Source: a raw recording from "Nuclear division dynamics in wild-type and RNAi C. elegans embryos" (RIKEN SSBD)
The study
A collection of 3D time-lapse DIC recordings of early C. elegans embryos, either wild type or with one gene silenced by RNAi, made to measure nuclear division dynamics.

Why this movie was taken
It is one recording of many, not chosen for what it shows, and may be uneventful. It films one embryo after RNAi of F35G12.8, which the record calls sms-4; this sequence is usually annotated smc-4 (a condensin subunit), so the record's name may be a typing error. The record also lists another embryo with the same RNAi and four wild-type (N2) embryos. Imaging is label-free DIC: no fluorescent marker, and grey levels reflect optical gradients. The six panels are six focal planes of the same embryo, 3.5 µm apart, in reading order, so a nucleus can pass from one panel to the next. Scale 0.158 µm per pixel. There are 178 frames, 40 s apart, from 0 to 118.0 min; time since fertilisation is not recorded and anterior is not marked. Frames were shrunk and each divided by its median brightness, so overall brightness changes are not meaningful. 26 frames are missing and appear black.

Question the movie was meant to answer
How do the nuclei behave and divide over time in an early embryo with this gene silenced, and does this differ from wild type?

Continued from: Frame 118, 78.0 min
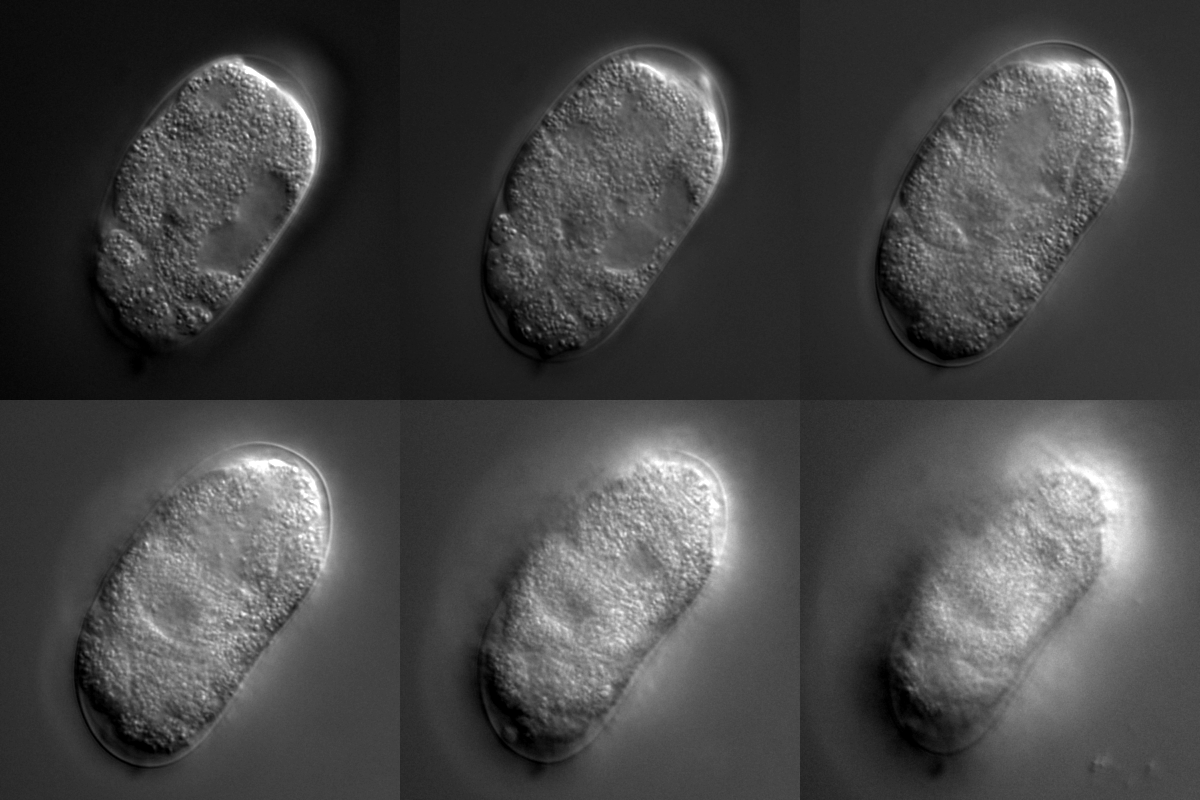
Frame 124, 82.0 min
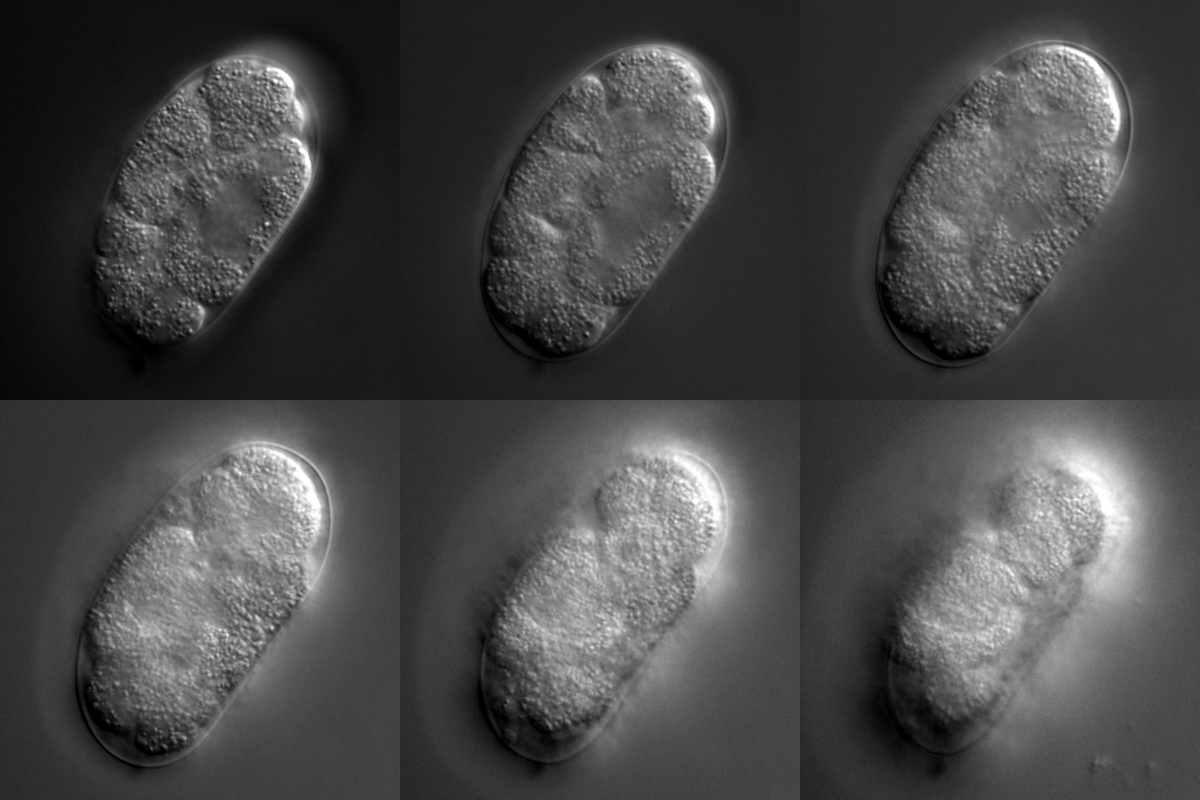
The posterior cell has gone into vigorous cytokinesis, and the middle cell with the joined nuclei is entering mitosis. Blebs form at the posterior surface by 78.7 min. A cleft then cuts inward, reaching deep into the mid-planes by 80.0 min, with smooth, granule-poor lobes in its mouth, probably blebs raised by actomyosin pressure. By 81.3 min a rounded cell is outlined at the posterior end in the deeper planes, while clefts divide the upper posterior region into several profiles. More than two lobes would fit a multipolar spindle in a polyploid cell, although blebbing or clefts between existing cells could contribute.

The middle cell's bean-shaped nuclear body keeps a faint notch where the two nuclei meet, then loses its crisp edge between 80.7 and 82.0 min, leaving a diffuse, granule-poor zone, consistent with envelope breakdown. Both chromosome sets would then share one spindle apparatus. As it does so, an arched boundary appears around this cell, so it is still, or again, separate from the posterior one.

Anteriorly, a curved boundary sharpens in the deepest planes and clefts reopen higher up by 82.0 min, so some anterior partitions probably survived. Contractility remains strong; whether the new furrows hold is the next test.

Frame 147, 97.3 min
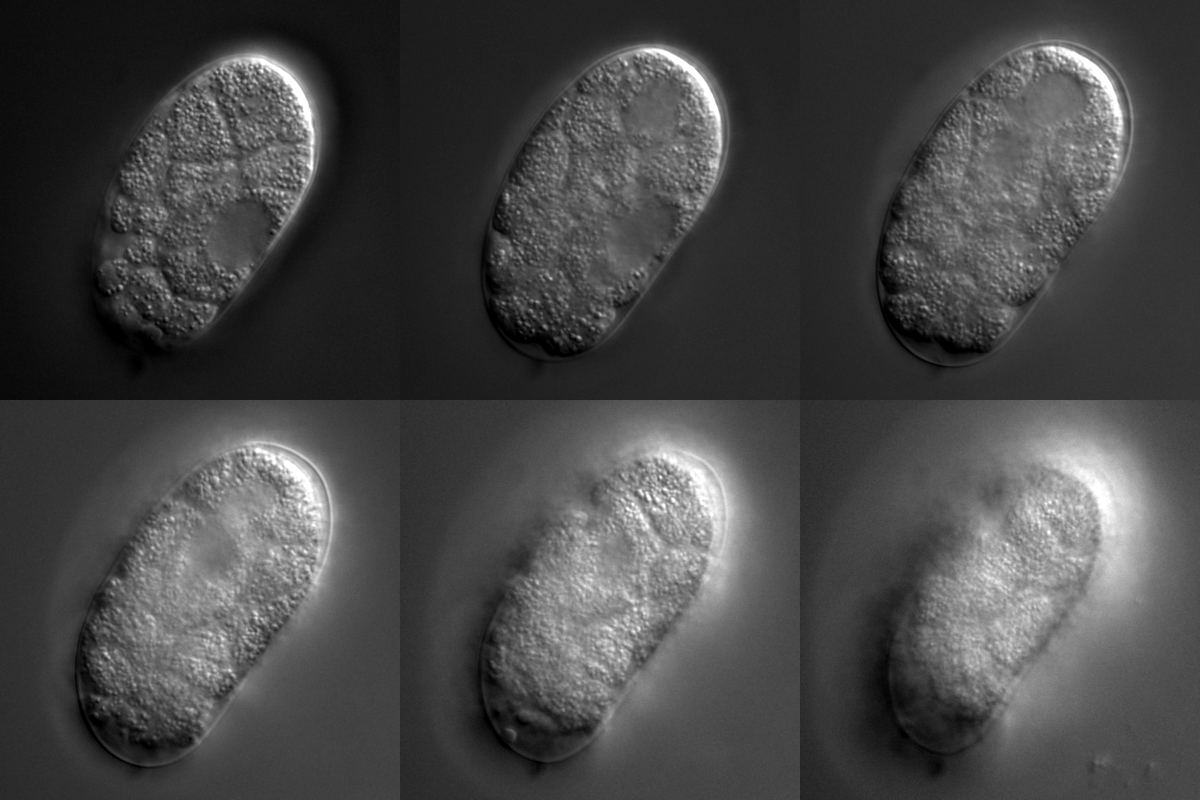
Several cells have left mitosis and returned to interphase, and for now boundaries persist around many of them. The posterior clefts and blebs flatten by about 92 min, but boundaries sharpen into a branching network over the posterior half in the uppermost plane by 94.7 min and remain at 97.3 min. Another boundary persists deep at the posterior end. The anterior end stays broken into small, granular lobes in which no clear nucleus is resolved.

Diffuse clear zones at 84.7–89.3 min resolve into large, rounded nuclei: one in the middle flank cell, one near the posterior tip and one deeper, toward the centre. All enlarge or sharpen by 94.7–97.3 min, fitting envelope reassembly and import-driven swelling. The posterior and central nuclei re-form side by side, so they may be sisters of the posterior cell's division, but this is not traced. The middle cell's joined pair returns as one outlined nucleus there.

More profiles than nuclei are evident. Some could be anucleate after failed segregation, though their nuclei may lie out of focus or be mitotic. At this time N2 embryos imaged the same way hold many small nuclei, the largest profiles 15–21 µm², against about 36–54 µm² for these three. Few, large nuclei favour delayed or failed divisions and polyploidy; ploidy itself is unmeasured.

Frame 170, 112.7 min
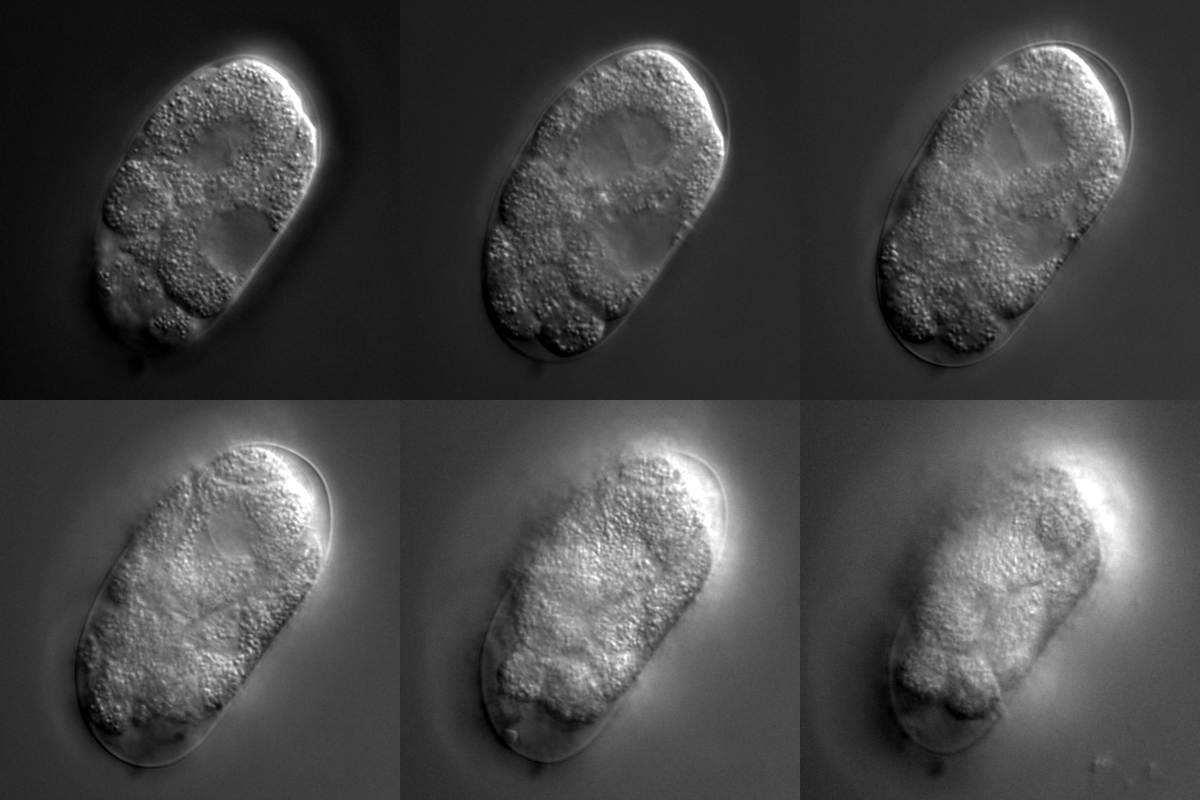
The posterior cells have probably merged into a multinucleate cell. The branching boundaries in the uppermost plane fade by 102.7–105.3 min, while the posterior and central nuclei draw together, their in-plane spacing falling from about 10 µm at 97.3 min to 6 µm at 112.7 min. From 105.3 min they abut in one broad clear area, and by 112.7 min thin, straight lines cross it, probably flattened nuclear envelopes pressed together. Microtubules and dynein could gather nuclei this way once they share cytoplasm. Nuclei in two cells flanking a thin membrane are less likely, because no boundary continues through the surrounding granules. Many of the posterior boundaries seen at 97.3 min were therefore short-lived, although a deep posterior one partly persists.

The middle flank nucleus stays large and sharply outlined throughout, with a profile of about 65 µm², so its cell remains in interphase. Anteriorly, rounded lobes bulge and clefts deepen from about 110 min, leaving space beneath the shell. This could be cytokinesis or blebbing, as no outlined nuclei are visible there.

Cytokinesis failure with continued nuclear growth fits condensin loss, probably through trapped chromatin, but no bridge is resolved.

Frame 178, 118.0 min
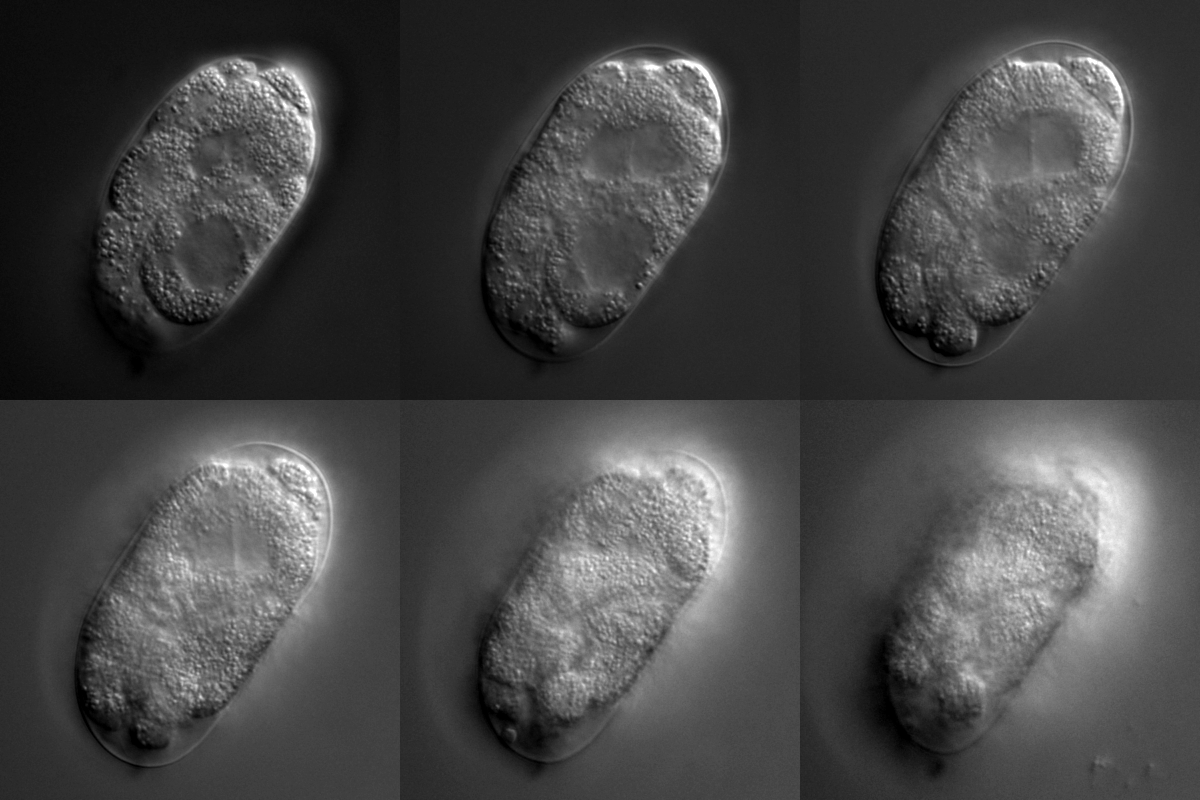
The posterior cell remains multinucleate and in interphase at the end of the recording. Its large nuclei stay pressed together, with a straight border now extending into a deeper plane, so they have probably grown or shifted without fusing. The border turns slightly as a unit, fitting adjoining envelopes carried by the cytoplasm.

The middle flank cell keeps its outlined nucleus, about 70–77 µm² in its largest profile, roughly twice that of a starting pronucleus. This cell slides toward the anterior end, its nucleus moving about 5 µm since 112.7 min, and rounds up behind a sharp curved boundary, while the anterior lobes shrink or sink deeper, leaving one narrow protrusion. A small granular body moves around the posterior tip; with no nucleus resolved, it could be an anucleate fragment.

The surface thus remains contractile while nuclei stay few and very large. N2 embryos imaged the same way are by now full of small nuclei, none with a profile above about 14 µm². This supports repeated nuclear cycling with failed cytokinesis, consistent with condensin loss, but bridges and ploidy were never resolved, and this embryo alone cannot establish the cause.

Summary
This zygote relies on nuclear envelope cycling, spindles and actomyosin furrows to share out one large cytoplasm. The pronuclei met at 0 min, and unequal cleavage was under way by 6.7 min. The AB and P1 nuclei then re-formed against the new boundary instead of inside their cells (11.3–16.0 min). AB divided ahead of P1 (20–24.7 min), giving four cells by 26.7–27.3 min. Cell partitioning then failed repeatedly while nuclei kept cycling: the P2–EMS boundary vanished by 32.7 min, ABa's furrow by 44.7 min, and the middle, ABp-derived cell's cleft by 76.0 min. In that last case two sister nuclei sat on either side of the cleft (68.0 min) and came together once it relaxed (76.7–78.0 min). Contractility surged at the posterior end at 78–82 min, a few large interphase nuclei followed by 97.3 min, and from 105.3 min nuclei abutted in the posterior cell, remaining together at 118.0 min. Rolling hid some contacts, so late lineages are only probable.

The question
The movie answers it largely. Nuclei kept cycling, but their divisions stopped yielding many small, separate nuclei. The first two rounds looked close to wild type in polarity, spindle orientation and AB-before-P1 order (6.7–27.3 min). They already differed in nuclear position: the two-cell nuclei lay 10–12 µm apart (12.7–17.3 min), against 21–25 µm in two N2 embryos, and 11–13 µm in the second embryo with this RNAi. At about 97 min the largest nuclear profiles here were about 36–54 µm², against 15–21 µm² in N2, with far fewer nuclei. Massive anaphase bridging is known after smc-4 RNAi (PMC4521082), and unresolved bridges can cause cytokinesis failure and polyploidy (PMC8160109), so condensin loss fits. DIC resolved no bridges or ploidy, the gene name in the record is ambiguous, and two RNAi embryos cannot establish cause.

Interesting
1. Late nuclei have about twice the profile area of the starting pronuclei (about 38 µm² at 0.0 versus 70–77 µm² at 118.0 min). They may be polyploid, or growing in unusually large cytoplasmic volumes. I am confident of the size, not the cause. Measuring histone fluorescence or DNA content alongside nuclear and cell volume would separate these.

2. Neighbouring nuclei press together along a straight border for several minutes without visibly fusing (112.7–118.0 min). Microtubules and dynein may gather them in shared cytoplasm; a thin cell membrane between them is less likely but possible. I am moderately sure. Membrane and lamin markers would test this, followed by acute dynein inhibition.

3. Sister nuclei stay at the cleavage plane after the first division (11.3–16.0 min) and again in the middle cell (67.3–74.7 min), where the cleft then regresses. Trapped chromatin tethering them is the simplest explanation; failed centring is the alternative. I am confident of the abnormal position, less of the tether. Histone and membrane imaging, and laser-cutting any bridge to see whether the nuclei spring apart, would test it.

